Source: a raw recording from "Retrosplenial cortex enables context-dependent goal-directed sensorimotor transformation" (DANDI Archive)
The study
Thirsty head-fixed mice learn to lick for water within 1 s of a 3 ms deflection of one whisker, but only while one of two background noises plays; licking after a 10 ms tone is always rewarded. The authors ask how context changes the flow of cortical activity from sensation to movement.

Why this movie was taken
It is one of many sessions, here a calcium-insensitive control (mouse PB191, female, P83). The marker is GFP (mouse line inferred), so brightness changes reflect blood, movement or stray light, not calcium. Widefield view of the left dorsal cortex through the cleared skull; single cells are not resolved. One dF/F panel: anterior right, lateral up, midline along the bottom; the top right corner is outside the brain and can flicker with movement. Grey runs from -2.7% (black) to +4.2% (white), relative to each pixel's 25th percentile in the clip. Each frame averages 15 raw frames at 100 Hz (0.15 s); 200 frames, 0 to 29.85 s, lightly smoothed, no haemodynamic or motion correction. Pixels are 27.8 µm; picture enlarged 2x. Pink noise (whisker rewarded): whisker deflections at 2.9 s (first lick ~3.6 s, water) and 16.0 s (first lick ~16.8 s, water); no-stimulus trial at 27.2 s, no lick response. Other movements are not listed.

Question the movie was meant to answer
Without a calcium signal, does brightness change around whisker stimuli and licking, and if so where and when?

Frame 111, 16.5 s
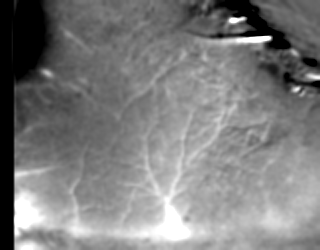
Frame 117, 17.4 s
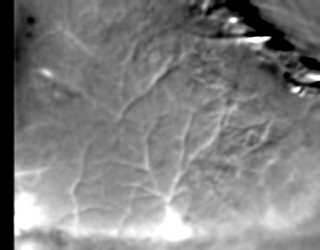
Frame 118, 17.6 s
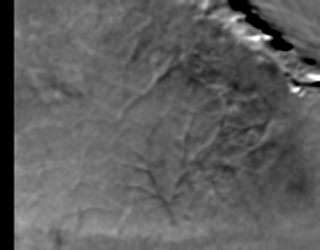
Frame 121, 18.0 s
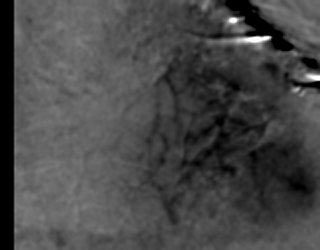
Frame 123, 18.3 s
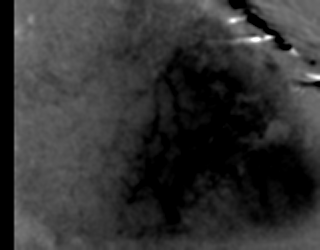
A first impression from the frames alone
The medial vein tree switches from bright to dark in about 0.15 s while the border stays displaced. Seen: at 17.4 s the trunk, its branches and the posterior midline are bright. At 17.6 s the trunk and nearest branches are dark, and by 17.9 s the whole tree is dark. The dark wedge at the anterolateral border, which marks the displaced state, persists through 17.6-18.0 s despite small changes. The oblique lateral vessel keeps its relief at 17.6 s. A simple return of the brain to its old position therefore does not explain the reversal. Inference: compliant veins may refill within a frame when intracranial or central venous pressure changes, giving a fast vascular signal that is not functional hyperaemia. A focus change or axial movement near the midline remains possible.

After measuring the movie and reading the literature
Midline brain veins can dim abruptly around licking
In a mouse whose brain glow does not report nerve activity, the large veins draining to the midline turned from bright to dark within 0.15-0.3 s after a lick, once in this clip, possibly because blood flowed back into them, although a tilt of the brain near the midline was not ruled out.

What speaks against the finding comes first. The border does not simply stay displaced: it partly returns in the two frames in which the vein reverses. The midline rim and posterior midline corner step with the trunk, and follow it through the clip (r=0.73 and 0.82). They might be sinus, or show the tissue tilting. Registered raw images, reflectance and pressure would separate these, and are not available.

The reversal itself is seen. Blood absorbs light, so in a GFP mouse a vein that loses blood brightens. Trunk contrast goes +1.33, -0.48, -1.31% over frames 117-119, against an SD of 0.17 and an extreme of -0.66 at other lines. Branches follow. It takes one to two averaged frames, and it is the one such drop in 199 steps. The other lick in the clip has none.

The profile is mainly even, without opposite flanks, as altered absorption would give and a shift or conserved blur would not. Four of 12 frame pairs with matched borders also match roughly in anterior brightness but have opposite trunk sign; these are one pair of episodes in one mouse, and the frontal patch differs. The step map is the inverse of movement onset (r=-0.82), so the switch looks like a movement state ending. That fits refilling or a tilt reversing. A template fit that first looked supportive predicts all steps equally well (r=0.98) and is discarded.

Other GFP movies give four further abrupt drops, five in all from three mice. One of five reverses sign, and one of five has the border clearly held displaced. An abrupt drop follows four of eight lick responses, so it is not a regular part of licking. One GCaMP movie measured shows none.

The 15-frame average hides the true speed but not the sustained change; the baseline cancels in the step but sets the sign; clipping shrinks it.

The source paper, in the passages read, does not discuss veins. The nearest opened paper, PMC11931294, reports early loss of haemoglobin in midline draining veins at locomotion and suggests compression by pressure. GFP occlusion at locomotion is also known. What is left as new is the abrupt drop around licking.

I conclude that the reversal is real, blood refilling is the most likely cause at about 50%, and midline tilt at about 35% is a serious rival. Pressure and venous compliance are untested. The practical point is modest: medial cortex in this preparation carries sub-second signals in the absence of a calcium indicator.

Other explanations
1. Axial movement, tilt or uneven illumination change near the midline, about 35%. For: rim and posterior corner move with the trunk; the border shifts in the same frames. Against: vessel-narrow profile without opposite flanks; trunk differs at matched border, though that border is far from the midline and cannot report its height.
2. Ordinary hyperaemia alone, about 8%. For: the anterior field falls in the same step, the frontal patch differs in the matched pair, and later frames are darker. Against: trunk contrast swings in 0.15-0.3 s. It probably explains why the trunk ends dark and not neutral.
3. In-plane shift alone, under 5% for the trunk (even profile, fixed peak); it does shape the oblique vessel.
4. Display, averaging or excerpting, under 5% for the step. Each frame averages 15 raw frames, so the true speed and any lick-rate movement inside a frame are hidden, and averaging could make a mixed frame 118. It would not produce the sustained change from 113-117 to 119-121. The 25th-percentile baseline is a constant per pixel and cancels in the step, but decides absolute sign, so 'bright' and 'dark' are relative to this clip. Clipping only shrinks the step. I saw no sign of a splice.

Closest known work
Nearest paper opened: PMC11931294, Eyre et al. 2025. Locomotion causes a fast haemoglobin decrease, with one illustrated constriction, in large midline draining veins before hyperaemia; it cites Gao and Drew for pressure rising with locomotion and returning when it ends. Same: vein type and early loss, later recovery. Different: locomotion and reflectance; here licking, GFP, and the offset. Left as new: only the abrupt drop (5 events, 3 mice) and one reversal with border position compared.
PMC12119086 (opened): GFP brightens at locomotion onset by haemodynamic occlusion, two-photon and widefield; the sagittal sinus is suspected in ACC. No abrupt medial vein switch in the passages read.
PMC4181491 (abstract opening only): most dural vessels constrict during locomotion.
PMC4764666, Gao and Drew 2016: not available, known through PMC11931294.
Garborg et al. bioRxiv 2025, abdominal coupling: seen only as a reference, not opened.

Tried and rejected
Onset-template prediction of the trunk step dropped as evidence after the placebo over all steps gave r=0.98. A template from the earlier offset explained less (R2 0.31; trunk -2.63 predicted, -4.23 observed). Trunk and border PC1 steps do not correlate (r=-0.05), but PC1 holds only 66% of border variance; other movies gave 0.35, -0.28 and -0.17. My earlier count of border held in 2 of 3 was too generous and is replaced by 1 of 5 events. Width (FWHM 9-12 px) is limited by clipping and 2x enlargement. Motion registration was impossible on dF/F alone. Searches for abdominal coupling did not return that work.

